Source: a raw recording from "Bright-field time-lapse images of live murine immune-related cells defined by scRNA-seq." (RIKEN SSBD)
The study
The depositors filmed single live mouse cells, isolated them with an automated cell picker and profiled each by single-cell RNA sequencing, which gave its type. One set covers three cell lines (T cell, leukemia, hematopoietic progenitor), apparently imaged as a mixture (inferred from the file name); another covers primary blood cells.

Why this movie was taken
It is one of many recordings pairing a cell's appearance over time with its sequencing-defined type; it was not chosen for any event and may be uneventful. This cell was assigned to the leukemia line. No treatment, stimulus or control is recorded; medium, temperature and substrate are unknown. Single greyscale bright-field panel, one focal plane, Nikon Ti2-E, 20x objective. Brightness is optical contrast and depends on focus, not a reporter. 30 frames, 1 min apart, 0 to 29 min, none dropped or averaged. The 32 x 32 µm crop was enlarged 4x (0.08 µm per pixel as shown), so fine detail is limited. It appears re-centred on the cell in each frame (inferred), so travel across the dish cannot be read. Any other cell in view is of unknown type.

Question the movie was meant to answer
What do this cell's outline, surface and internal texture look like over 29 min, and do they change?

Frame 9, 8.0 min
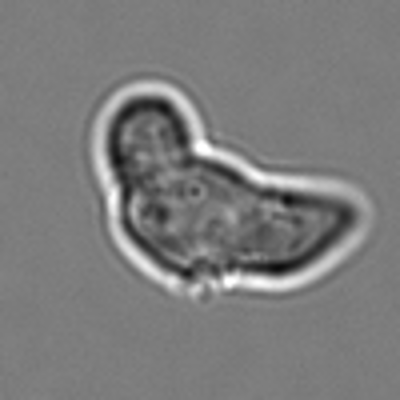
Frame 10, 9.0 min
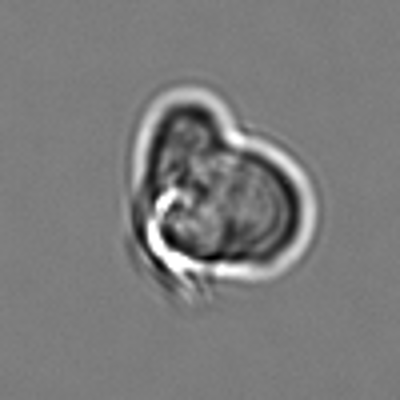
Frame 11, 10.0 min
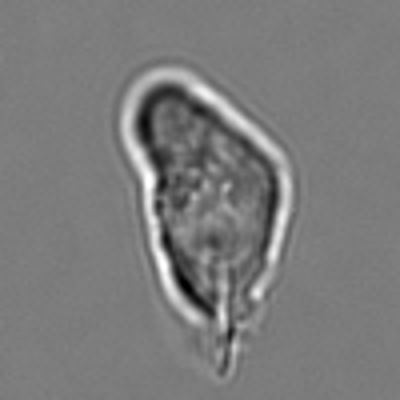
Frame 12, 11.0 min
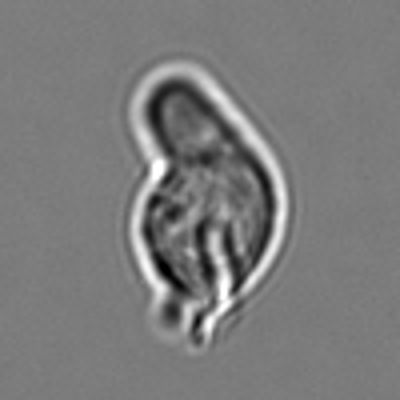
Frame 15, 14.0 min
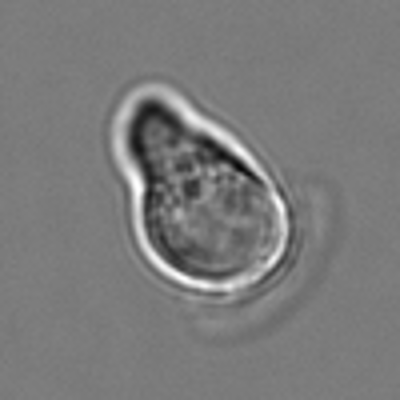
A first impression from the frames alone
A long medial line continuous with the leading blade persists while the cell runs, and may be a medium-filled groove in a folded front. Seen: at 10 min a short line joins the leading projection. By 11-12 min it is a bright core with dark flanks running deep into the body, and it keeps this profile out into the free blade. At 13 min it is displaced toward one flank, and by 14 min it is gone and a broad crescent occupies that end. At the ordinary cell edge, bright lies on the medium side and dark on the cytoplasm side, so dark-bright-dark is what a narrow gap between two cell surfaces could look like. Inference: the front sheet may be folded into a keel or trough that extends back along the cell surface, rather than being a simple spike. A structure lasting at least three minutes in a running cell is longer-lived than most fronts in this movie. A similar but briefer line at 4 min also met a leading flap during a run. A solid upright ridge seen out of focus remains an equal alternative.

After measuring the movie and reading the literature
Running leukemia cell's front line resembles a sheet edge-on
In one of four filmed mouse leukemia cells, a bright line with dark borders reached from the pointed front far back over the body during a run, and its contrast fits a thin solid sheet seen on edge out of focus better than a fluid-filled groove.

The decisive test, a focus stack or a membrane and fluid stain, cannot be run on these movies. What follows rests on contrast in one plane.

The line is real. In five of 30 frames, forming two episodes, a bright core with dark flanks runs from a leading projection back over the body of this cell. At 10-13 min it is about 6-13 um long including the free blade and 0.5-1.1 um wide, far above background noise. It crosses the outline without changing sign and is gone at 14 min, when a crescent occupies the front. Single-frame recording and interpolation cannot have produced it.

The crop is re-centred, but faint background pattern can be registered. The cell moved toward the blade by 16 and 17 um in the minutes ending at 11 and 12 min, then slowed and nearly stopped. The blade is therefore the leading end. A general link with running does not hold: of seven well-tracked fast steps in this cell, four end in a frame with the line, all in one episode, and three do not. Minute sampling cannot show that one structure persisted.

The groove is the weaker reading. The free part of the blade is the clean test because only medium surrounds it. Read with the sign of the ordinary cell edge, its profile implies less optical path than medium in all 12 rows examined in two frames. In simulations, about 90% of solid objects on the other side of focus give that result and only 3% of grooves. A solid object also fits better in all 12 rows, though by a modest margin. The front edge shows the same inversion at 14 and 16 min, but not cleanly at 9 min. Evidence against certainty: rows are correlated, models are one-dimensional, the condenser aperture is unknown, and the best comparison blade in another cell gives a tie under one setting. Over the body, where cytoplasm contributes, a shallow groove remains possible.

Two of three other leukemia cells form similar bright-cored blades; none clearly repeats the long body line. One progenitor and one T-line cell, both round, show neither in the frames viewed.

No source paper was found. Light-sheet work on HL-60 cells already describes free-standing lamellar pseudopods that begin as linear ridges and that conventional microscopy misses. The likeliest account is such a sheet, edge-on and out of focus. That it is solid, upright and actin-based is inferred. What is left as new is the length of the line over the body, in one of four leukemia cells.

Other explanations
(a) Medium-filled groove or trough in a folded front: about 10% for the free blade, about 20% over the body. For: same sign as ordinary cell edges; frame 13 fits passably (R2 0.72-0.79). Against: worse in 12 of 12 rows, net deficit in 12 of 12 rows where only 3% of simulated grooves give one; generally weak outer halos in the free blade. Groove over the body joined to a solid blade is not excluded.
(b) Two sheets side by side or one curled sheet with an unresolved gap: about 8%. No two walls resolved, but 0.32 um pixels cannot decide.
(c) Internal fibre, nuclear fold or vacuole: about 3%. Against: the line leaves the outline into the free blade.
(d) Debris, clipping or image processing: about 1%. Against: absent in frame 15, attached to the leading blade, profile wider than interpolation overshoot.

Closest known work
Nearest: PMC5614560 (Fritz-Laylin 2017; opened, passages read). Lattice light-sheet imaging of HL-60 cells: thin free-standing lamellar pseudopods (780 nm mean thickness), most projecting into medium without touching the coverslip, born as linear ridges, merging into rosettes; conventional light microscopy fails to identify them; similar planar protrusions in Jurkat T cells by SEM. Same: leukemia-derived crawling cell, thin leading sheets, ridge form, similar scale. Differs: 3D fluorescence v one-plane bright field; the passages read do not describe one long ridge reaching back over the body in a run. Left as new: only that length and layout, in one cell.
PMC8042924 (Leyden 2021; opened, passages): Rac1-induced dorsal lamellar ruffles in RPE1 cells, linear, folding and collapsing. Differs: optogenetic, epithelial.
PMC9986612 (abstract only): Amoeba proteus surface dynamics; different cell. PMC11520405 (abstract only): out-of-focus migratory immune cells in phase contrast; concerns focus, not ridges.

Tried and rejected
Automatic ridge search: missed frames 12-13, fired elsewhere. Registration of most steps in frames 1-7 and after 25 failed closure or had weak peaks, so no travel is claimed there beyond the qualified 3>4 and 4>5 steps. Double integrals of the frame-5 flap and frame-11 spike not interpreted. Frame-10 front polarity mixed. Simulated contrast does not match the uropod's size, so fitted widths and phases are not reported as dimensions. Condenser aperture 0.5 run stopped with an empty groove set. A general link between line and running was checked against step counts and dropped. Searches for a lengthwise crest in leukocytes found nothing closer.

